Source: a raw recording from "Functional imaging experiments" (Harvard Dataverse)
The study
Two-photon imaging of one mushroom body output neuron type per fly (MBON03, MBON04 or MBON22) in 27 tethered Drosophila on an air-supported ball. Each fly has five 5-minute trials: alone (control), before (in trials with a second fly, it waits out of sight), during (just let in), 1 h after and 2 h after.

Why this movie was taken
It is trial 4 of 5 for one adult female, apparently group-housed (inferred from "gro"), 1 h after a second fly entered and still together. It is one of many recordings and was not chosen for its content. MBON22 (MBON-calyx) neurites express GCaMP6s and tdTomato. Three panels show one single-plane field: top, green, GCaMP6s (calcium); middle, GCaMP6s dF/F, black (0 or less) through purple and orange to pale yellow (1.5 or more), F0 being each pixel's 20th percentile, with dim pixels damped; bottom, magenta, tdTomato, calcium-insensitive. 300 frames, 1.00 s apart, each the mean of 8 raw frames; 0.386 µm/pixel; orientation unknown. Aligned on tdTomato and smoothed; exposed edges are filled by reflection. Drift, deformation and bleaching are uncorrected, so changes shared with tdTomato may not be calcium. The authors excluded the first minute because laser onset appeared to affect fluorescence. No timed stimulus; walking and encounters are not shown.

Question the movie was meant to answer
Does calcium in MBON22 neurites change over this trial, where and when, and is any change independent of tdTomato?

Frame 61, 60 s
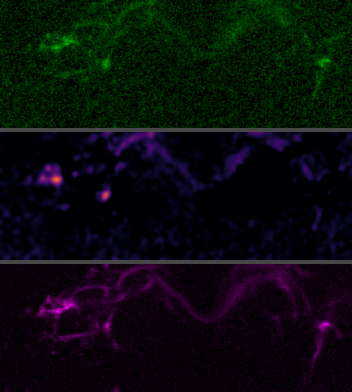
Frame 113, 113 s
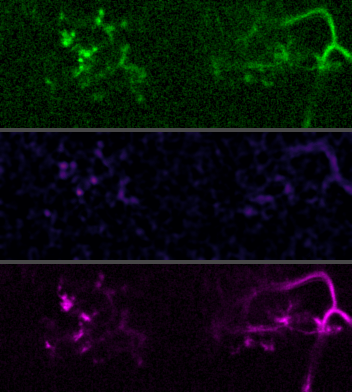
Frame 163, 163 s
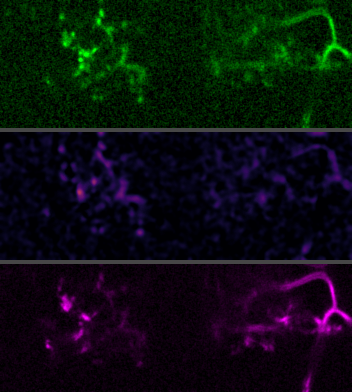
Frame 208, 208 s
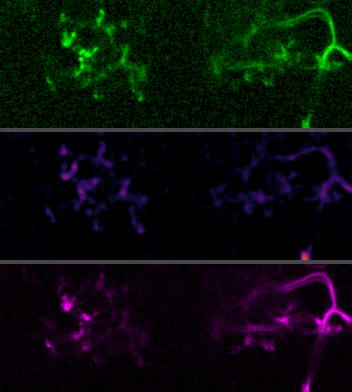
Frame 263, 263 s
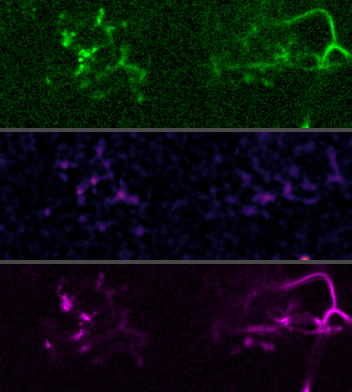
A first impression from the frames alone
Two sets of MBON22 neurites move in opposite directions in GCaMP6s. Frames: at 146 s the endings near the fork and an outer bead have high dF/F while the inner branch has almost none; by 154-163 s the inner branch is raised and the endings have faded. The notes measured a loss of about a quarter in the inner branch with nearly unchanged tdTomato, then a rise of about half from that low. Established: a global change in excitation or detection should not drive the sets apart. Inference: either two cells of the same type intermingle here, perhaps one from each hemisphere, and are driven differently, or one cell has compartments with separate calcium control. Opposed activity in a left-right pair would be of interest for lateralised processing, but depth settling at 148-153 s remains a caution.

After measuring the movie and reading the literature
Intermingled fly neurites carry two calcium signals
In one fly, in the one of five trials where both were clearly active, two intermingled sets of labelled neurites showed different calcium signals that parted in opposite directions for about 20 seconds, probably because they belong to two different cells.

What cannot be shown comes first. This is one fly, one plane and one 20-second event; nothing here traces the neurites to cell bodies, so "two cells" and "left and right" are inferences. Two clearly active signals are seen in one of five trials.

The divergence is real. In frames 144-147 the inner forked branch had lost about a quarter of its GCaMP while tdTomato fell by a tenth or less; ten seconds later it was above its usual level. The endings near the fork were modestly raised, then faded. Focus slipped at 148-153, but the low comes before that and lies below 20 of 20 frames with the most similar red image, in both arbors. The rise in the other set was within its matched range, so the low is the stronger half. With the window held out of the fit both signs remain.

The change splits neurites that are interleaved within each arbor. Clustering tiles by depth-corrected GCaMP gives the same division in five of five trials, and resting green-to-red ratio, not used for clustering, predicts it almost perfectly. In the four other trials this mostly separates one active set from one that is nearly flat. Still, each set correlates with itself across the field better than with its neighbours in five of five trials, even after the other set is removed.

One-second averaging could blend depths during motion, and smoothing blends neighbours, but smoothing would make the sets more alike, and the low spans four well-focused frames. There is no projection. A single plane does mean that unseen parts of each neurite are untested.

Two cells are the simplest reading. Each hemisphere has one MBON-calyx with terminals in both crepines, and two parallel fibres cross between the arbors in deep frames. Against a left-right pair, the second set shows no mirror-image trunk, and another labelled cell type remains possible.

Whether the sets truly oppose each other is unsettled. Long-window correlation is no more negative than independent slow signals give (P = 0.33), and it is positive at 151-225 and in the other four trials. Yet extreme frames in this trial were opposite 21 times and alike 4 times, more than any circular shift gave; about half of those frames lie in the window chosen beforehand.

The record is silent and the paper was not found. Nearest is larval work showing independent left and right Kenyon cells and lateralised output neurons under one-sided odour. What is left as new is unprompted, differing activity in intermingled neurites labelled as one adult type. Multicolour labelling in several flies would decide.

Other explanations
1. Focus, motion, deformation: about 0.04. For: excursion at 148-153; single plane. Against: low precedes it, is below 20 of 20 depth-matched frames in both arbors; 18 excursions show no consistent change (mean A -0.051, B -0.047 log2).
2. One cell with axon and dendrite compartments: about 0.15. For: compartments can differ and resting calcium can change G/R. Against: both sets lie in both arbors, with correlation across the field. Not excluded without tracing.
3. A second cell of another type in the driver: about 0.18. For: no mirror symmetry, different G/R, B flat in 4 of 5 trials. Against: nothing direct.
4. Reciprocal control of the two sets, as an account of the opposition: about 0.15. For: 21 opposite against 4 same frames in this trial. Against: P = 0.33 for the most negative long window, r +0.30 in 151-225, and positive overall correlation in 4 of 4 other trials (0.20-0.46). It could coexist with two cells.
5. Bleaching, display scaling, saturation: about 0.01. Gamma inverted; 0.1 percent saturated, removed in clustering; interleaved sets cannot be split by a global factor.

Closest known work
Nearest: PMC13537232 (opened, passages). Larva: Kenyon cell odour responses almost wholly ipsilateral, left and right operating as independent populations; some MBONs lateralised, MBON-a2 with an ipsilateral bias. Same: left and right copies can carry different signals. Differs: larva and one-sided odour, not ongoing activity in the adult.
PMC10225628 (abstract only): larval MBON-a1/a2 are calyx output neurons responding to strong odour.
PMC4273437 (opened): anatomy of the adult MBON-calyx; no activity.
PMC7909955 (opened, passages): adult connectome lists MBON22; no physiology in the passages read.
PMC10945696 (opened): no mention of MBON22.
PMC6629933 (abstract only): bilateral contrast in lateral horn neurons.
Left as new: unprompted, differing calcium in two intermingled sets labelled as adult MBON22, in one fly.

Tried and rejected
Focus as the cause. Brain motion as trigger. Leakage of A into B as the source of B's cross-field correlation: partial correlation stays 0.64-0.73. Circular masks: masks from another trial agree. Long-window anticorrelation not supported, but the count of opposite frames is in excess in this trial, so reciprocal control is left open. Assigning the crossing fibres by G/R failed: too few deep frames. A check failed on a missing module; the last search was refused.

